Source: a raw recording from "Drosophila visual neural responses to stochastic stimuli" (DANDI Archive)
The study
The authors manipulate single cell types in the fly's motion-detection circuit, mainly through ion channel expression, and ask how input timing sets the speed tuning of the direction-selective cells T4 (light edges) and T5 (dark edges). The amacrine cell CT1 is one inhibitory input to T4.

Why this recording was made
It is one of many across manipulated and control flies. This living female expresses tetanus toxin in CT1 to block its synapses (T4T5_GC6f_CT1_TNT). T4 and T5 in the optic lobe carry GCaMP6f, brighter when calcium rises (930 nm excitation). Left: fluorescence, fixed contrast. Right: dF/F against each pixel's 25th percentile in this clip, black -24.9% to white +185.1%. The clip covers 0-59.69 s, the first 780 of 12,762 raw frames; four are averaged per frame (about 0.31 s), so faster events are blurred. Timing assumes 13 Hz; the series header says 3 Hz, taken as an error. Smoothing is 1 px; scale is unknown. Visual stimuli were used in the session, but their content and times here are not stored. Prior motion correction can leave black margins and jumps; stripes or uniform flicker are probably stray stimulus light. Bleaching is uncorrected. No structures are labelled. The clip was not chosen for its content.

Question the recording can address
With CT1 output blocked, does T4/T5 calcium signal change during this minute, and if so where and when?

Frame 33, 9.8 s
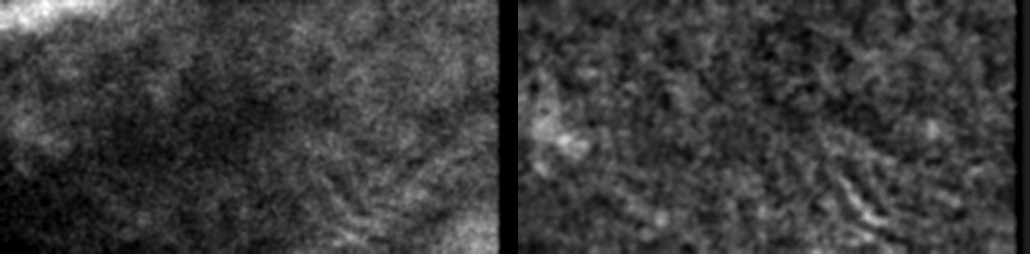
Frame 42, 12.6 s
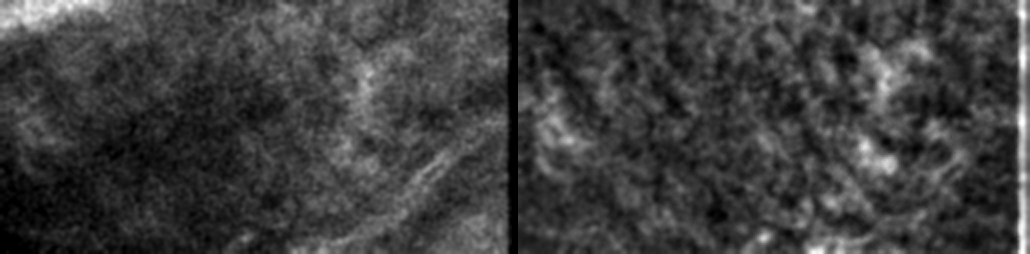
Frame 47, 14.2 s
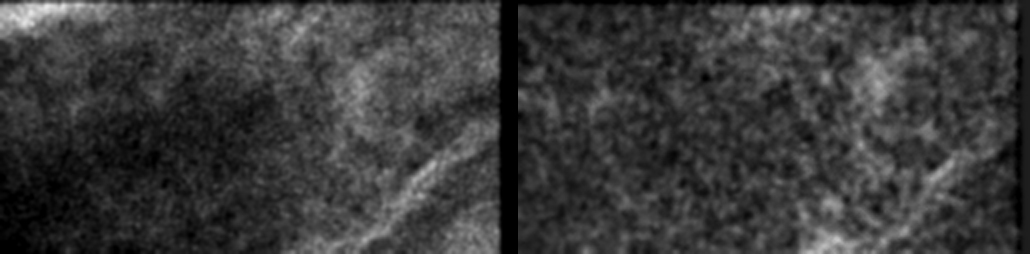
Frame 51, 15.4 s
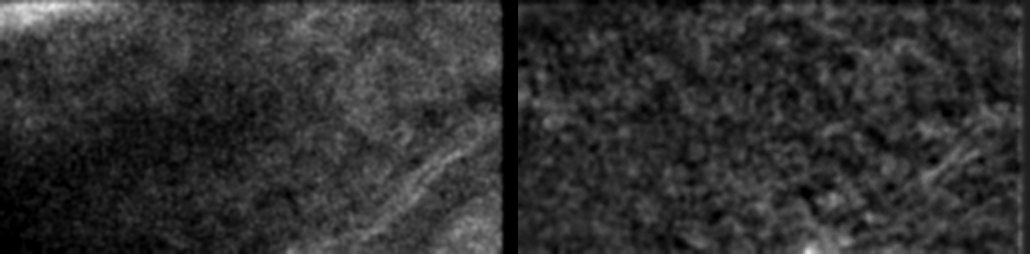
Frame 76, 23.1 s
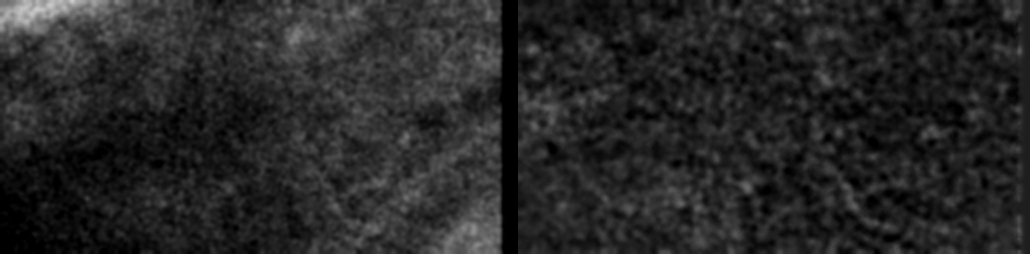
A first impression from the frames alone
A shared cycle of about 24 s could restore the missing stimulus timing. From the notes: field brightness rises near 8.6 and 35 s and again from 57.2 s, and the other examined flies share bright periods. The first step adds equal light to dim and bright tissue, whereas the later rise scales with tissue brightness. Inference: one repeating protocol may leave stray light as a time stamp, with different epochs differing in light or in calcium drive. Once aligned, the scattered bursts of this fly could be compared with controls, which is the only route here to an effect of CT1 block.

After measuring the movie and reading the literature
Leaked stimulus light dates fly motion-cell responses
Background light, probably leaking from the fly's visual display, rises and falls every 24-25 seconds at the same times in 5 of 5 comparison recordings, but only weakly and not significantly in this fly, so it can serve as a shared clock but cannot yet show an effect of blocking CT1.

The tests that would settle this, periodicity over the full recordings and stimulus logs, cannot be run on 60 s clips. In the fly where the cycle was proposed it is not significant: dim-pixel autocorrelation is 0.24, the match to other flies' template is r 0.3-0.5 with shift fractions 0.08-0.16, and its first bright epoch ends about 8 s early. Large movement, a falling baseline and clipped dark pixels blur its clock.

Across the other recordings the idea holds. In 5 of 5 flies, of three genotype classes, the dimmest pixels brighten and dim every 24-25 s in the same phase from clip start (autocorrelation 0.83-0.97, template r 0.90-0.98). In 4 of 5 the change is clearly an added offset rather than a gain; TNT 2548 is less clean. Movement does not follow it. Averaging or excerpting cannot create a shared phase, though only 2.4 cycles are seen. Stray display light is the best explanation; it is inferred, since no stimulus log is stored.

The brightness changes as ramps of several seconds. In the two controls and the Tm3-Slo fly, 95-100% of local T4/T5 events fall on ramps against 45% by chance (p 0.04, 0.11, 0.01). Light and dark edges crossing the screen would do this. A related lab always begins T4/T5 recordings with such edges (PMC13211874). The edge identification remains inference.

In the main fly the first step is additive and the 39-45 s rise scales with tissue brightness, as the reader said; the 57 s rise does not scale.

The hoped-for comparison by genotype gives a weak lead. In steady epochs, event clusters appear in 11 of 15 fly-epochs from three CT1-blocked flies and 2 of 15 from three comparison flies. With a stricter threshold and trimmed windows this shrinks to 6 of 15 against 2 of 15. The main fly's second plateau keeps 3 of 27 frames after a motion cut, so it cannot support the claim, and a common dF/F threshold shows little contrast. Only TNT 2761 shows clear, motion-robust flashes under steady light. I put a CT1 effect at about one in seven.

The source paper could not be opened; its abstract does not mention this. Stimulus light contaminating two-photon images is known (PMC7515906). What is new is only its use as a clock for these clips. The next step is to align all full recordings by dim pixels and score steady-epoch events blind to genotype, with movement matched.

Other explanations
(1) Whole-field calcium rhythm as the cause of the cycle: 0.03. Against: same phase across flies and mostly equal change in dim and bright tissue. For the main fly's second rise calcium is likely, since it scales with brightness.
(2) Motion or drift: 0.02 for the five flies (floor-shift |r| at most 0.21). For the main fly it is serious: 5-95% displacement about 11 x 9 px.
(3) Laser or detector cycle locked to scan start: 0.03. Against: calcium events sit on the ramps in 3 of 3 non-TNT flies.
(4) Bleaching or settling: accounts for the falling main baseline, not for the shared cycle.
(5) Processing: averaging four frames, smoothing, display clipping and 60 s excerpting cannot create a phase-shared 24 s cycle, but excerpting limits it to 2.4 cycles and clipping distorts the main fly's darkest pixels. A wrong frame rate would change seconds, not the match.
(6) For the genotype contrast: movement, focal plane, responsiveness, arousal or chance; together about 0.85.

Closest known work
Nearest opened: PMC13211874 (passages). Same: T4/T5 GCaMP6f recordings start with ON and OFF edges in four directions for ROI selection; background is subtracted; blocking inhibitory C2/C3 makes T4 respond to light onset. Differs: other neurons, and no light leak used as a clock. New here: only the use of the leak to align these unlabelled clips, and an unproven CT1 lead.
PMC7515906 (passages): states that stimulus light in the detector range gives an image artefact. Same cause; they filter it out.
PMC8371135 (passages): CT1 responses and GABAergic input to T5; no CT1 block with events under steady light in the passages returned.
PMC7069908 (passages): review of T4/T5 inputs including CT1; no such test in the passages returned.
PMC9474608 (source): not openable.

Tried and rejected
- Mean-trace autocorrelation: no 24 s period in the main fly, weak in TNT 2548 (0.37); dim pixels used instead.
- Correlation of events with ramp slope: p 0.03-0.11 in four flies, 0.49 main, 0.86 TNT 2548.
- Additive/gain split: works in other flies, uninformative in the main fly (partial r 0.12 and 0.19).
- Common dF/F threshold: ramp-versus-lit contrast much weaker.
- Earlier count of 8 of 9 against 0 of 9 steady epochs omitted two dark epochs; with them it is 11 of 15 against 2 of 15, and with a stricter threshold and trimmed windows 6 of 15 against 2 of 15. Claim lowered.
- First attempt at shift measurement failed and was rerun.
- Full 12,762-frame autocorrelation: cannot be run here.

